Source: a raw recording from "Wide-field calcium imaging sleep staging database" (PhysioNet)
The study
A collection of GCaMP recordings from 12 mice at 16.81 Hz, with every 10 s epoch scored by the authors as wake, NREM sleep, REM sleep or artefact. As its title says, it is a sleep-staging database of wide-field calcium imaging.

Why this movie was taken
It is one minute of one recording from mouse Ms11, picked to include a change of scored state if there was one, not for what the images show; it may be uneventful. Live widefield imaging of the whole dorsal cortex; front of the brain apparently up. GCaMP reports calcium; single cells are not resolved. Mid-grey is baseline, white +1.7%, black -1.7%; outside the brain is black. Scored states, 10 s each: awake, awake, NREM, awake, awake, awake (NREM epoch 20-30 s). 504 frames cover 0-60 s (about 0.12 s apart), each the mean of 2, enlarged 4-fold. Scale not recorded. The whole-brain mean appears to have been removed, so shared slow waves are hidden and regions can look opposed. One contrast serves the whole movie. The record does not explain the small black and white spots.

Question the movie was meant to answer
How does the spatial pattern of cortical calcium signal vary over this minute, and does it differ between epochs scored differently?

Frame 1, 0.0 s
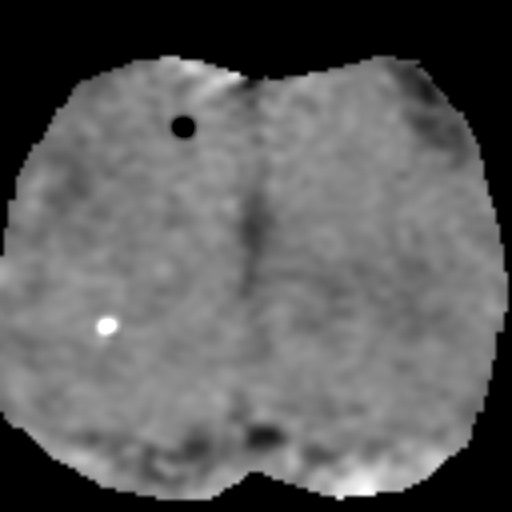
The dorsal cortex of mouse Ms11 is filmed through GCaMP, whose fluorescence rises as calcium enters active neurons, so each point pools the activity of many cells and their processes. Frontal and motor areas lie anteriorly, somatosensory cortex laterally, and visual and retrosplenial areas posteriorly. Thalamic input, local circuits and callosal fibres normally coordinate them, often symmetrically across the hemispheres. In other work, wakefulness brings varied regional patterns tied to movement and sensation, whereas NREM neurons alternate between firing and silence in slow waves that sweep the cortex. The recording asks whether regional patterns change around one NREM-scored epoch at 20–30 s; with the brain-wide mean apparently removed, a wave shared by all areas would be hidden.

The mouse is now in an epoch scored awake, and most of its cortex sits close to baseline, with no strong region-wide or mirrored activation. Relative signal is lower along the midline and in patches at the posterior midline, where the sagittal sinus and its confluence probably lie, so blood absorption or slight brain motion may contribute. The uneven anterior and posterior margins are similarly ambiguous, and the compact spots are unexplained. A single quiet instant cannot confirm wakefulness.

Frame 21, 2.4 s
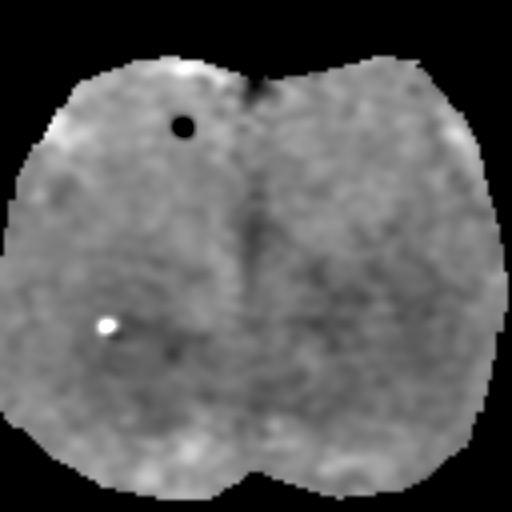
The cortex is drifting into a weak front-to-back imbalance, with parietal and anterior visual areas falling below the brain-wide mean in both hemispheres. Parietal cortex declines on the two sides together, reaching about 0.2–0.3% below the mean by 2.4 s; in the hemisphere without the compact spots the low area extends into lateral cortex, which was slightly low from the start. Frontal cortex stays slightly above the mean, and both anterolateral margins turn from dark to bright at about 1 s. Such a gradual, roughly mirrored change probably reflects shared thalamic or callosal drive, or arousal-related input favouring frontal and orofacial motor areas. With the mean removed, the posterior areas may simply be rising less than the rest, and slow blood-volume changes could also contribute.

The posterior margin changes far faster. It darkens at about 0.25 s, clears, then darkens by about 1.5% in the unspotted hemisphere at 0.5 s and clears again within about 0.1–0.2 s. Steady sinus absorption cannot do this, and GCaMP usually decays more slowly after firing stops, so brief brain motion is likelier. The pattern fits quiet wakefulness, perhaps with a small movement, but does not establish either.

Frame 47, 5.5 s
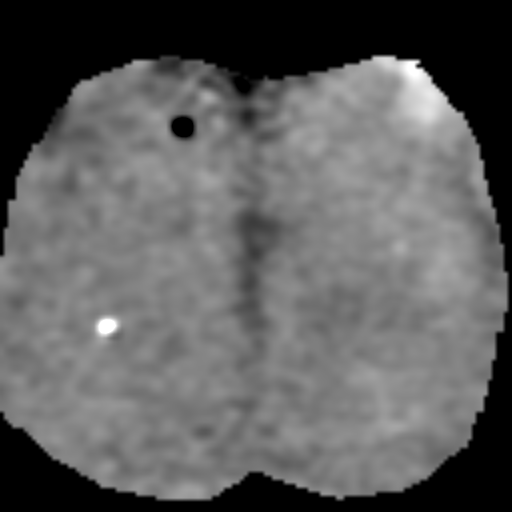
The front-to-back imbalance has dissolved. Parietal and visual areas return toward the brain-wide mean in both hemispheres by about 3.9 s, while the brighter posterior margin fades too. A bilateral shift that lasts only a few seconds fits a passing change in shared thalamic or arousal-related input, though a matching change in blood volume would look similar. Lateral, probably somatosensory, cortex ends within about 0.1% of the mean on both sides, so no distinct regional activation replaces it.

The strongest change is at the edges. The unspotted hemisphere's posterior margin darkens for a single moment at 2.7 s. The spotted hemisphere's anterolateral margin, fading since 2.4 s, flares to about +1.6% at 3.8 s and falls below baseline by 5 s, as the opposite frontal pole brightens from about 4.4 s. A flare that appears within 0.2 s and mostly fades in another 0.2 s favours motion over orofacial firing, weakening my earlier orofacial motor reading; a dark band beside the bright unspotted margin at 2.9–4.4 s also fits a displaced edge. The midline and its frontal end darken from about 2.5 s, probably the sagittal sinus and its tributaries, supporting a vascular or motion contribution.

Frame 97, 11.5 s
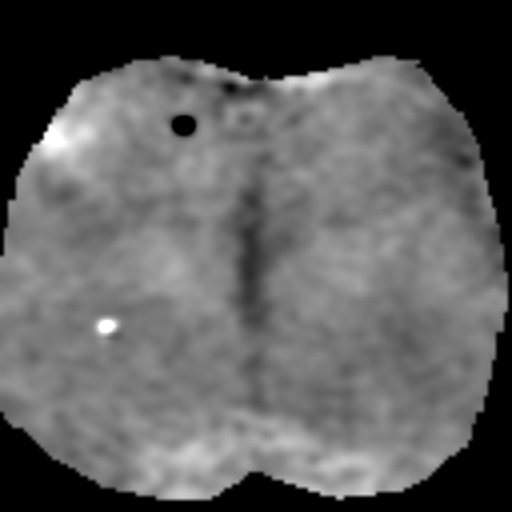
The cortex, still scored awake into its second epoch, swings from a posterior rise to a posterior dip. Parietal and visual areas climb gradually on both sides, visual cortex reaching about 0.3–0.4% above the brain-wide mean near 7.7 s, with a brighter focal patch in the unspotted hemisphere. They then fall, and by 9.5 s parietal cortex is about 0.2–0.25% below the mean in both hemispheres, with the low area reaching farther laterally in the unspotted one, while frontal cortex sits about 0.3% above. This largely fades by 10.5 s. A bilateral swing over several seconds would fit shifting thalamic and arousal-related drive, as would blood-volume changes; with the mean removed, frontal and posterior areas are partly forced to oppose.

By 11.5 s, roughly paired paramedian patches, probably limb or trunk sensorimotor cortex, suggest callosal or shared thalamic coordination.

The strongest changes are less clearly neural. The unspotted hemisphere's posterior margin darkens by over 1% for one moment at 10.3 s. The spotted hemisphere's anterolateral margin, low since before 7.5 s, darkens further at 11.2 s and flips strongly bright within about 0.2 s. Such reversals favour motion, although orofacial activation remains possible.

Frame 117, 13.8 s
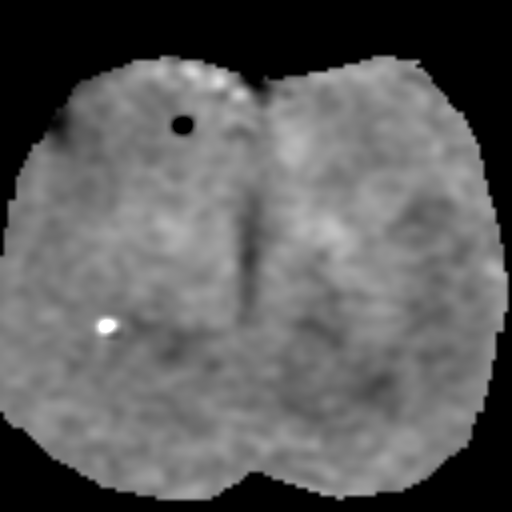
Paired paramedian sensorimotor areas, probably limb or trunk cortex, rise again slightly above the brain-wide mean. The pair from 11.5 s is still faintly visible at 12.3 s, sinks into the background by 12.6–13.0 s, and re-forms at 13.5–13.8 s. The spotted hemisphere's patch reaches the slightly higher level, while the unspotted one climbs from farther below and is the more compact. This recurrence strengthens the case for shared thalamic or callosal drive. Meanwhile, parietal and visual cortex dips on both sides, most persistently in the unspotted hemisphere's visual area from 12.3 s, where lateral cortex also falls by 13.5 s. The renewed front-to-back imbalance could reflect small movements or shifting arousal during scored wakefulness, but neither is shown.

The spotted hemisphere's anterolateral margin peaks near 11.7 s, is gone by 12.3 s, and stays dark from 12.6 s. At that same peak the midline is darkest and longest and the unspotted hemisphere's posterior margin darkens for a single moment, so motion or a vascular change best explains all three. A brief orofacial response followed by blood-volume absorption remains possible.

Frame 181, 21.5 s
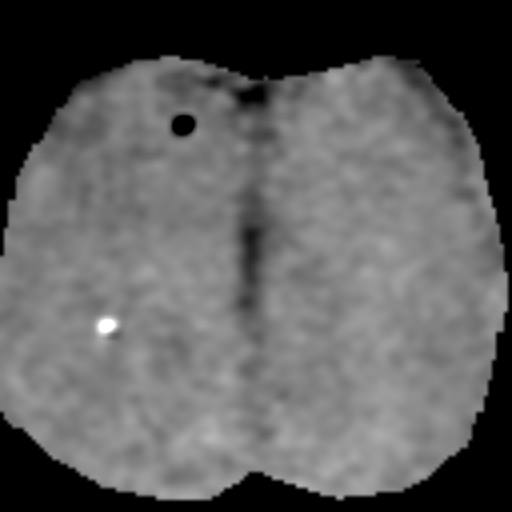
The cortex becomes more spatially even as it enters the NREM-scored epoch, with no distinct regional pattern yet marking that state. The paired sensorimotor rise peaks near 14.2 s, and with the posterior dip it largely dissolves by 15.1 s. A band of frontal-to-lateral, probably somatosensory, cortex in the unspotted hemisphere then rises to about 0.3% above the mean at 16–17.5 s, without a mirrored partner, and blends in by about 20 s. A small posteromedial patch, probably retrosplenial or medial visual cortex, rises in the spotted hemisphere, is strongest at 16.3 s and mostly fades by 17.7 s. Both could be local activity, though a vascular origin is possible.

This later evenness fits quiet cortex, but also slow waves shared by all areas and removed with the mean; similarly even moments occurred in scored wakefulness.

Just inside the epoch, the unspotted hemisphere's posterior margin darkens for about 0.2 s at 20.3 s and both anterolateral margins brighten briefly near 20.7 s, probably a small shift of the brain. The midline stays about 0.7–0.8% below the mean across the scored boundary, and its frontal end has been dark since about 14.5 s, so sinus absorption does not visibly change with the scoring.

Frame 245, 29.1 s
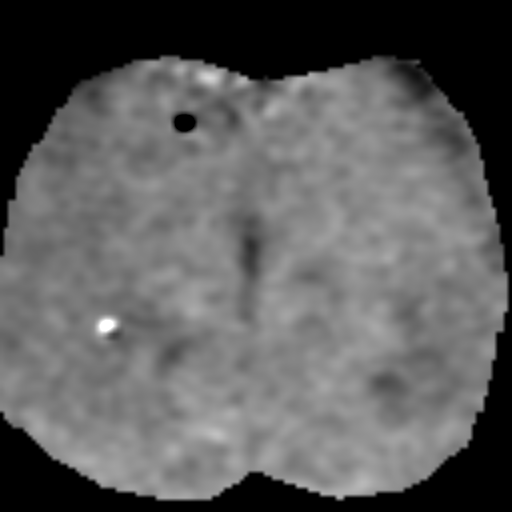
Within the NREM-scored epoch, the cortex returns to a weak front-to-back imbalance, so the evenness at its start was not a lasting feature of this state. Somatosensory cortex rises slightly above the brain-wide mean by 24.0–25.3 s on both sides of the midline, more broadly in the unspotted hemisphere, where lateral cortex reaches about 0.3% by 26 s. Cortex beside the midline instead falls on both sides at 25.5–26.5 s, as the midline reaches its darkest and fine dark branches extend sideways from it. This looks like the sagittal sinus and draining veins absorbing more light, so blood volume probably shapes this pattern.

Frontal cortex is relatively high at 26.5 s, and parietal and visual cortex then dips bilaterally, deepest near 28 s and lower in the spotted hemisphere's parietal area. By 29.1 s this has mostly dissolved. It resembles the imbalances in scored wakefulness, so it does not by itself distinguish the states. Uneven slow-wave activity or shifting thalamic drive could produce it, but no wave is seen crossing the cortex, and one shared by all areas would be hidden.

The margins flicker briefly at 28.4–28.5 s, probably a small shift. The midline shortens and fades by 29.1 s, still within NREM scoring.

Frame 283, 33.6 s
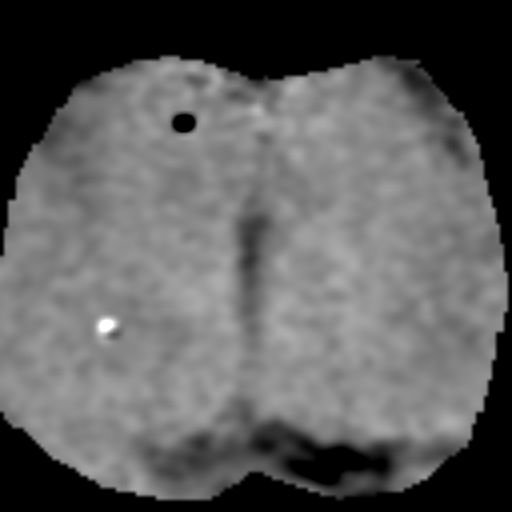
As scoring returns to awake at 30 s, posterior cortex swings from a dip to a brief rise before the pattern evens out. In the last moments of NREM scoring, parietal cortex dips on both sides, about 0.2% at 29.8 s, with the low area spreading into lateral cortex in the unspotted hemisphere. The dip lingers at 30.7 s, so it outlasts the scored boundary, and by 31.6 s parietal and visual cortex instead sits about 0.1–0.25% above the mean bilaterally, returning toward baseline by about 32.5 s. Withdrawal and return of shared thalamic drive or an uneven slow wave could produce this, as could blood volume.

The frontal midline margin darkens at 30.7–31.4 s and turns bright by about 32 s. Between 33.5 and 33.6 s, a much stronger dark band appears along the posterior margin, about 1.6% below the mean in the unspotted hemisphere, probably over the transverse sinuses and their confluence. Onset within about 0.1 s and a vessel-like course favour brain motion or a venous change over silenced visual neurons. Movement on waking could cause this, but it comes over 3 s after the scored change, no behaviour is shown, and posterior darkening also occurred near 0 s in scored wakefulness.

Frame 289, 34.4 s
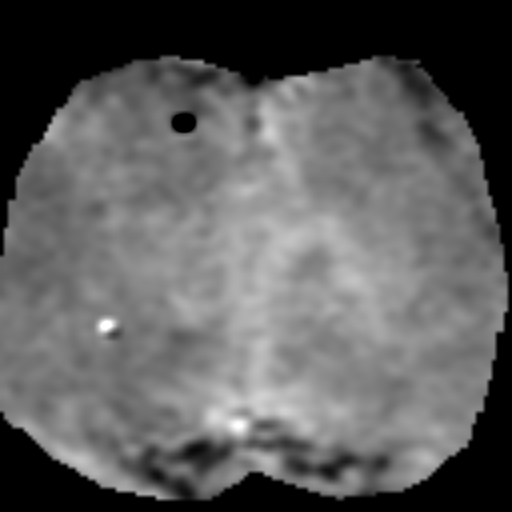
The cortex leaves its even state within a fraction of a second: paired paramedian areas, probably limb and trunk sensorimotor cortex, rise from about 0.2% to 0.4% above the brain-wide mean by 33.8 s. By 34.1–34.4 s the rise forms a broken arc around a lower centre in the unspotted hemisphere, peaking near 0.55%, while lateral and much of frontal cortex sits lower. This speed and rough symmetry fit calcium entry driven by shared thalamic or callosal input, perhaps as the mouse moves its body, though no behaviour is shown. Mean removal, with so dark a posterior margin, lifts the rest of cortex by less than 0.1%, so it explains only part.

The brain probably shifts too. At the posterior midline, the smooth dark patch breaks into adjoining bright and dark spots from 33.8 s, as displaced vessel edges would, strengthening motion over simple venous filling. The posterior dark band deepens in the spotted hemisphere until 34.2 s, then thins on both sides.

The midline, about 0.6–0.8% below the mean until 33.6 s, climbs to about 0.6% above it by 34.3 s. Over the sagittal sinus this is more likely motion or reduced blood absorption than local firing, and it could inflate the neighbouring cortical rise.

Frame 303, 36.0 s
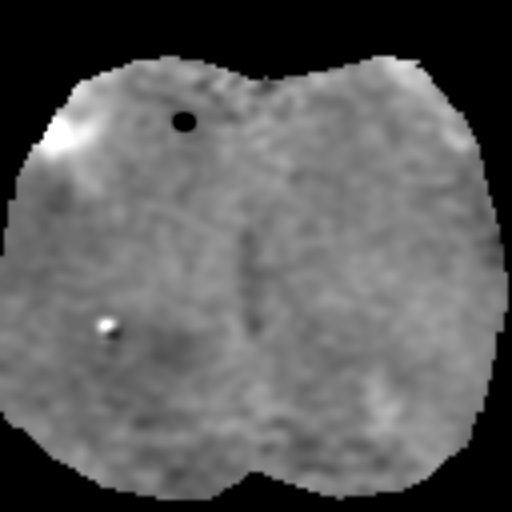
The rise in paramedian sensorimotor cortex subsides over about 1.5 s. Its arc loses definition by 34.6 s, but the unspotted hemisphere still holds about 0.3–0.4% until 34.9 s and nears 0.1% only by about 35.9 s, while the spotted side falls sooner to about 0.2%. The midline beside it drops back much faster, by 34.5 s. A cortical signal that outlasts the midline's flare and declines slowly is compatible with calcium clearing after a burst of firing, though motion and blood volume probably contribute.

The midline does not return to its earlier dark level: it settles within about 0.2% of the mean. Less blood in the sagittal sinus, or a lasting change in brain position, could explain this.

The posterior band clears first in the spotted hemisphere, by about 35.2 s, but persists opposite until 35.8 s and then fades sharply. The spotted hemisphere's anterolateral margin brightens at 34.6 s, wavers, then peaks at 36.0 s, spreading inward as the opposite margin turns from dark to weakly bright. Orofacial motor activity could produce this pairing, but its timing with the vessel changes favours motion. Parietal and visual cortex dips in the spotted hemisphere from about 35.4 s, possibly from locally reduced firing.

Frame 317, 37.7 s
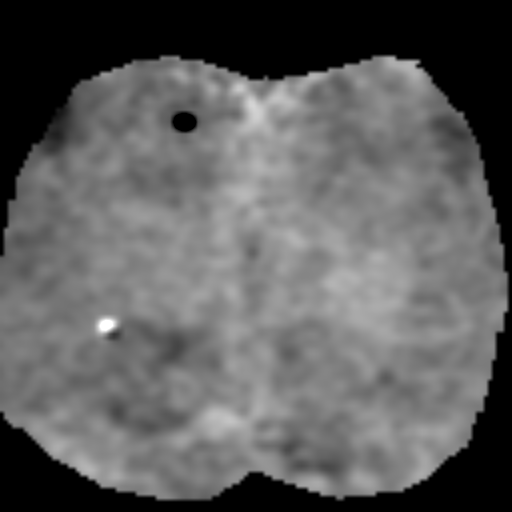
The sensorimotor cortex rises again, and this time it holds for over a second, making local calcium activity more plausible than for the burst at 34 s. Paired areas, probably limb and trunk cortex, climb from about 0.1% to 0.25% above the brain-wide mean between 36.0 and 37.7 s, to similar levels on the two sides, with a broader lateral extension in the unspotted hemisphere. The midline stays close to the mean with little change, so its brightening cannot explain this rise, and both posterior margins are comparatively quiet. Shared thalamic or callosal drive would fit, although blood volume may contribute.

Parietal and visual cortex stays about 0.2% low in the spotted hemisphere and sharpens into a distinct patch. Parietal cortex opposite sits slightly above the mean, with only a faint low area close to the midline, so this is a one-sided posterior dip rather than a true front-to-back imbalance. Reduced local firing or unequal blood volume could produce it.

The spotted hemisphere's anterolateral margin loses its brightness between 36.3 and 36.6 s and is dark by 37.1 s; the opposite margin darkens over the same interval. So fast a reversal, as the frontal midline brightens, favours motion or blood redistribution over orofacial firing.

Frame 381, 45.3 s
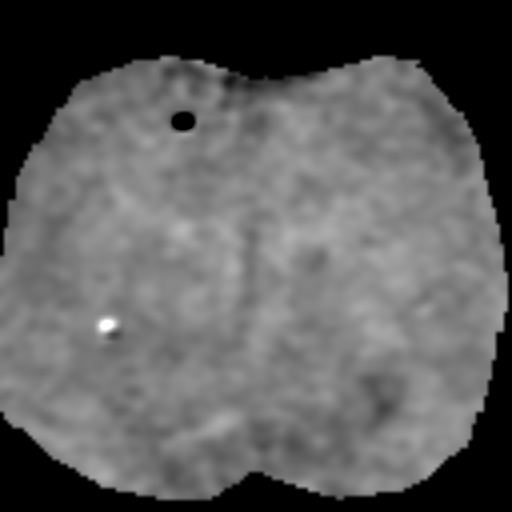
The cortex keeps its sensorimotor rise while still scored awake, and a difference between the hemispheres becomes its steadiest feature. Paired paramedian areas stay about 0.2–0.35% above the brain-wide mean through 45.3 s, apart from a brief weakening near 42.5 s. In the unspotted hemisphere the rise spreads into lateral, probably somatosensory, cortex, strongest at about 0.3% near 39–40 s and still near 0.2% at 43–45 s, while opposite lateral cortex remains about 0.1% below the mean. Lasting over seconds, this fits unequal sensory or postural drive to the two sides, though slow blood-volume change or altered brain position would look similar.

The spotted hemisphere's parietal and visual dip largely recovers between 38.8 and 39.4 s.

A compact patch of posterolateral, probably visual, cortex in the unspotted hemisphere instead falls progressively below its surroundings, emerging near 41 s and deepening to about 0.5% by 44.4 s. It has no mirrored partner, and a smaller low focus appears in sensorimotor cortex near the midline. Locally reduced firing is possible, but such small, stationary patches could equally be dilated vessels absorbing light.

The midline sinus region is only mildly dark, most so near 39 s, and drifts back to the mean by 45 s.

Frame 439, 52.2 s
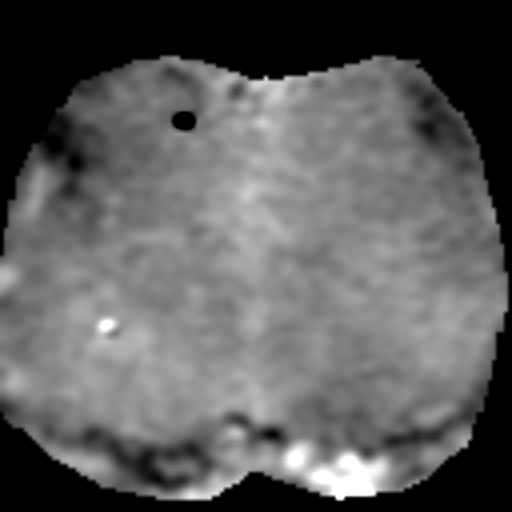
The brain probably shifts beneath its vessels in two episodes while the mouse remains scored awake. The first begins at 46.1 s, when the posterior margin turns deeply dark on both sides within about 0.1 s. It persists in the unspotted hemisphere until about 48.2 s; meanwhile, the spotted hemisphere's anterolateral margin flips from dark to bright at 47.1 s and fades within half a second. The second begins at 51.2 s with the posterior margin dark on both sides. By 51.7 s it flips bright in the unspotted hemisphere, bordered by thin dark lines by 52.2 s, while the opposite margin alternates and the midline begins to brighten. Such adjoining opposite signs fit displaced vessel edges better than visual neurons firing, and body movement could drive them, though none is shown.

Lateral somatosensory cortex of the unspotted hemisphere stays about 0.2% above the mean throughout, so brief motion alone does not explain it. Visual cortex there dips near 50 s. From about 51 s, parietal and visual cortex of the spotted hemisphere climbs to 0.3–0.4%, slower than the edge reversals and possibly local activity, though motion may contribute. The low posterolateral patch narrows to a streak at 46.5 s, favouring a vessel, clears by about 48 s and returns faintly by 50–51 s.

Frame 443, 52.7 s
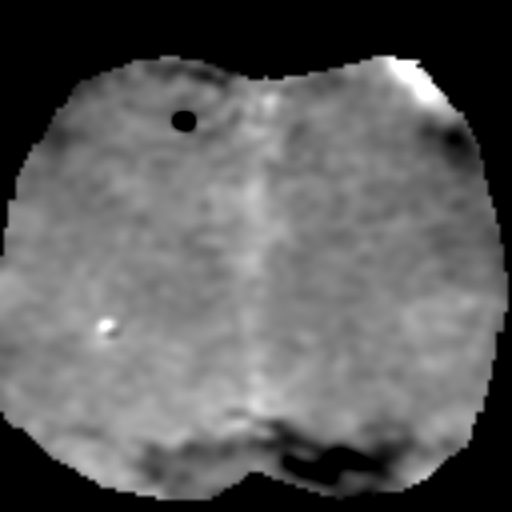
The brain probably rocks back and forth beneath its vessels in a series of rapid displacements. In the unspotted hemisphere, the posterior margin is bright until about 52.3 s, partly dark at 52.5 s, nearly clear at 52.6 s and deeply dark by 52.7 s. The same hemisphere's frontal edge stays dark until 52.6 s, then flips bright within about 0.1 s, with a dark patch beside it. GCaMP usually dims too slowly after firing stops for such reversals, so motion is likelier than visual or orofacial activity.

The midline brightens along much of its length, reaches about 1% above the mean at 52.5–52.6 s and partly fades, probably as the sagittal sinus moves or briefly holds less blood. The adjoining paramedian brightening broadens and shrinks with it, so limb cortex activity cannot be separated from it.

Parietal and visual cortex of the spotted hemisphere stays high, about 0.3–0.45% at 52.3–52.5 s, without following each margin reversal; the parietal part then falls while the visual part holds. Local posterior activity could produce this, but it coincides with the displacements, so motion may contribute. Body movement during scored wakefulness could drive the shifts, but none is shown.

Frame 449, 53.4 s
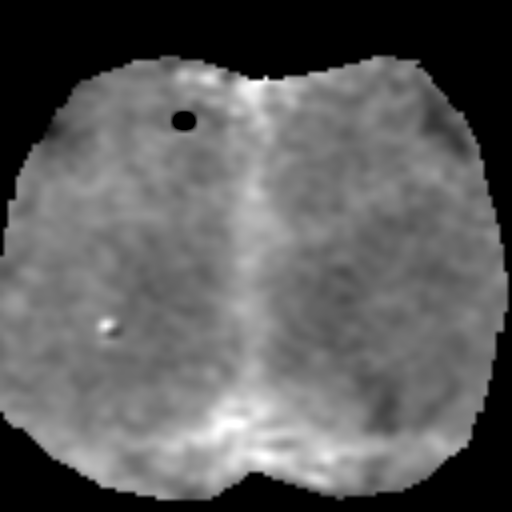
The brain probably keeps shifting beneath its vessels, while a slower change along the midline may have a separate cause. In the unspotted hemisphere, the frontal edge loses its brightness by 52.8 s. The posterior dark band spreads into the spotted hemisphere by 53.0 s, thins through 53.3 s, then turns bright on both sides by 53.4 s, a reversal too abrupt for visual neurons alone.

The midline brightens again, peaks near 1.2% above the mean at 53.0 s and fades gradually, without reversing when the posterior band does. A temporary fall in sagittal sinus blood, with less absorption, could explain this, though motion or medial cortical activity remains possible.

The spotted hemisphere's posterior rise subsides over this second: visual cortex falls from about 0.4% to the mean by 53.4 s. Parietal cortex drifts below the mean on both sides from about 53.0 s, deeper and reaching lateral cortex in the unspotted hemisphere. This steadier dip could reflect reduced shared thalamic drive, but blood volume or mean removal could also produce it. The dark posterolateral streak reappearing there from 53.2 s again favours a vessel.

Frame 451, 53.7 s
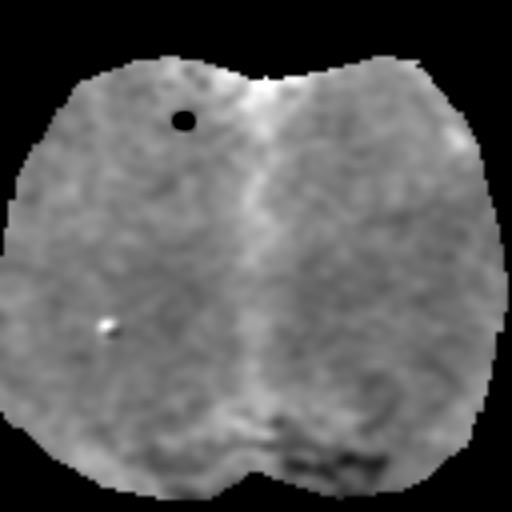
The brain probably swings again beneath its vessels, and the midline and parietal signals now change with it. Between 53.4 and 53.6 s the posterior margin flips from bright to dark, deepest in the unspotted hemisphere, while the midline loses most of its brightness and the bilateral parietal dip nearly levels out. By 53.7 s the midline brightens again, the dip partly returns, and the darkness retreats toward the posterior edge behind a weakly bright strip. This corrects my last note: the midline is not independent of the posterior margin, and the parietal dip is not steady enough to favour reduced thalamic drive. Bright edges can also push the remaining cortex down through mean removal.

The anterolateral margins lose their darkness, and the unspotted one turns bright by 53.7 s. Orofacial cortex could be firing there, but the shared timing favours motion, with sinus blood redistribution possible. No distinct regional activation emerges elsewhere.

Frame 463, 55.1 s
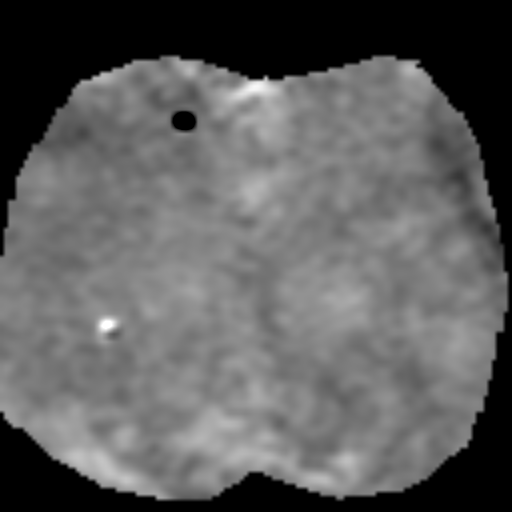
The brain probably settles after one more displacement, while the midline returns toward baseline on its own schedule. The posterior margin darkens deeply on both sides at 53.9 s, thins by 54.2 s, lingers mainly in the unspotted hemisphere at 54.4 s and turns weakly bright by 54.6 s. The midline stays bright through this reversal, then fades only between 54.6 and 55.1 s, with its central part becoming slightly dark. This qualifies my last note: the two can change together but are not locked. Sagittal sinus blood refilling after a brief fall could explain the later fade, though medial cortical activity or motion remains possible.

The parietal dip weakens unevenly and is mostly gone by 54.9 s. By 55.1 s paramedian parietal or trunk sensorimotor cortex instead sits slightly above the mean, clearer in the unspotted hemisphere. Shared thalamic drive could lift it, but both anterolateral margins darken as it appears, so mean removal or blood volume may contribute.

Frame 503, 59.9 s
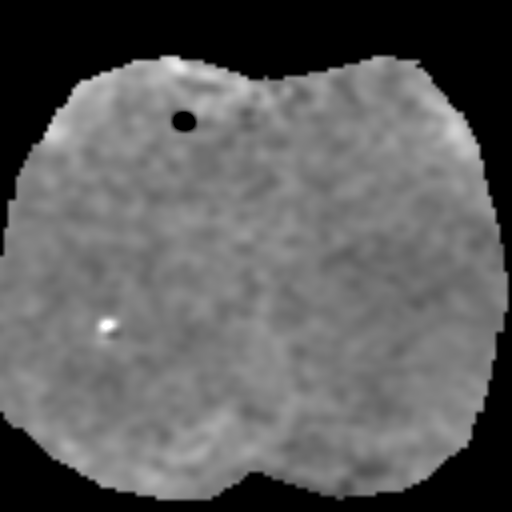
The cortex lets its weak paired paramedian rise fade by about 57.4 s, too slight to separate shared thalamic drive from blood change, and the brain probably shifts again, so my reading that it had settled was premature. At 57.3–57.5 s the unspotted hemisphere's posterior margin turns strongly bright, with a dark patch beside it at 57.5 s, both anterolateral margins brighten, and the frontal midline dips from bright to dark; all of this reverses by about 57.8 s, favouring displaced vessels over visual firing. A dark central midline streak, probably sagittal sinus, deepens only during that event, leaving a faint remnant.

Lateral and parietal cortex of the unspotted hemisphere then dips at 59.0 s, without an equal partner, and lateral cortex is still nearly 0.2% low by 59.9 s, as both anterolateral margins brighten. Locally reduced firing, blood volume or mean removal could explain it.

Over the minute, weak front-to-back imbalance and even cortex occur in both scored states. Strong edge events appear only in scored wakefulness, with weaker ones near 20.5 and 28.4 s inside NREM, and the midline stays far less dark after 34 s than before, a step that does not match the scored boundaries. With one NREM epoch, no cortical pattern clearly separates the states.

